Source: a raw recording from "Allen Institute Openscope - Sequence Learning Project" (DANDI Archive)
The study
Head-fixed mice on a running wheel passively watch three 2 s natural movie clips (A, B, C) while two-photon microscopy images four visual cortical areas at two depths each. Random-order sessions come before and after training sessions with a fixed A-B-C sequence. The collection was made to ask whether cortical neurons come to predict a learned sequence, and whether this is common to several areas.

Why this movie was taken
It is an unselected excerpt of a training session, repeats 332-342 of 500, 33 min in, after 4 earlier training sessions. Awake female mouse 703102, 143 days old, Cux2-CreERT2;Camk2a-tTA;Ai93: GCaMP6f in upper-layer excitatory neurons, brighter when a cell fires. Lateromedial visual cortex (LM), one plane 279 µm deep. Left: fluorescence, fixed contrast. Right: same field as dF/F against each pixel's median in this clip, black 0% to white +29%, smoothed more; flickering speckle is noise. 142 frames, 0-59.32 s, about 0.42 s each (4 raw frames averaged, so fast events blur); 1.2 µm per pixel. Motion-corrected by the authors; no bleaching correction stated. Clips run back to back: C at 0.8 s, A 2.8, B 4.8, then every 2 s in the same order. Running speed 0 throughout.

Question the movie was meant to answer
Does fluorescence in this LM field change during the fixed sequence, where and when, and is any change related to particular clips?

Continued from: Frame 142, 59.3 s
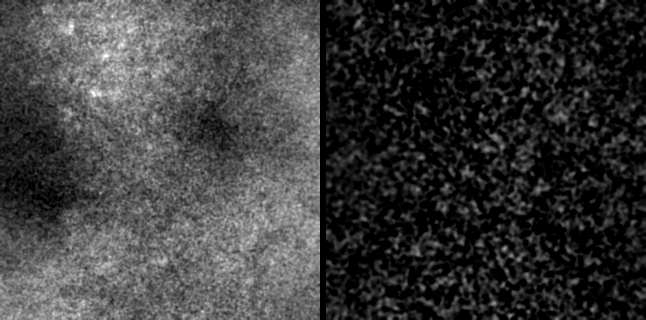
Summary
Upper-layer pyramidal cells in LM integrate visual and local cortical input. When they spike, calcium enters and GCaMP6f brightens, dimming as calcium is cleared. Here most cells and processes fire sparsely, usually for a second or less, while the animal stays still. Three sites fire in A at 3.4-3.8 s, and three others early in B at 11.4 s. An upper-left cell bursts with its dendrites in B at 11.8 s and stays bright into C (14.7 s). A cell beside the right-hand vessel shadow is active from C through A (19.4-23.6 s). The same upper-left cell fires around two C-to-A switches (38.7-40.0, 44.6-45.9 s), the second time with a cell at the left shadow's tip.

Beneath this, the diffuse signal, probably neuropil, follows the clips: about 1.6% up in mid-B, falling as B ends, and about 1.2% down through most of A.

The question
Yes, fluorescence changes, and two changes are related to clips. First, the diffuse signal over nearly the whole field is raised in every full B and low in every A after a brief rise as A opens; C is intermediate and variable. Fixed structures do not change with it, so axial movement is unlikely, but stray light from the clips is not excluded.

Second, one small site below the right-hand shadow brightens 0.5-1 s into seven of ten A clips (most clearly at 3.8, 15.6 and 21.5 s) and in no B or C. A lower-right site fires at three successive B onsets (5.0, 11.4, 17.2 s), then stops. Other bright cells show no fixed clip, and some cross clip boundaries.

Ten repeats in fixed order cannot test prediction. Clip-dependent diffuse signals also appear when clips come in random order in another mouse's LM, so the effect does not require the fixed sequence.

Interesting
1. Neuropil and somata follow different rules: the diffuse signal repeats with the clips while most cells fire irregularly. Other work in mouse V1 found neuropil responses more reliable than those of neighbouring cells (PMC5519560), since each patch pools many processes. A similar low-A, high-B pattern appears in another LM session of this mouse and in V1 of a second mouse, but not in AM of a third. Confidence in clip-locking is high, in a neural origin moderate. Record with the laser off and average all 500 repeats.

2. The site below the right-hand shadow misses some A clips. Its input may vary, or responses of one or two spikes may go undetected; in transgenic GCaMP6 mice under typical population imaging only a minority of such events were detected (PMC8060029). Confidence in its A preference is high, in its being a soma low. Trace it through the whole session and into random order.

3. Some cells stay active for about 3-4 s across clip switches (11.8-14.7, 19.4-23.6 s). This could reflect recurrent excitation or an internal state, with slow clearance extending the signal. I am confident of the duration, less so of continued spiking. Spike inference on raw frames, pupil tracking and targeted electrical recording would test it.

4. The upper-left cell's dendrites dim by 12.2 s while its soma stays bright, suggesting faster calcium clearance in thin branches. Confidence is moderate, since the plane may have shifted, though the branches did not return at 12.6 s. Fast volumetric imaging with a structural red label would separate these.

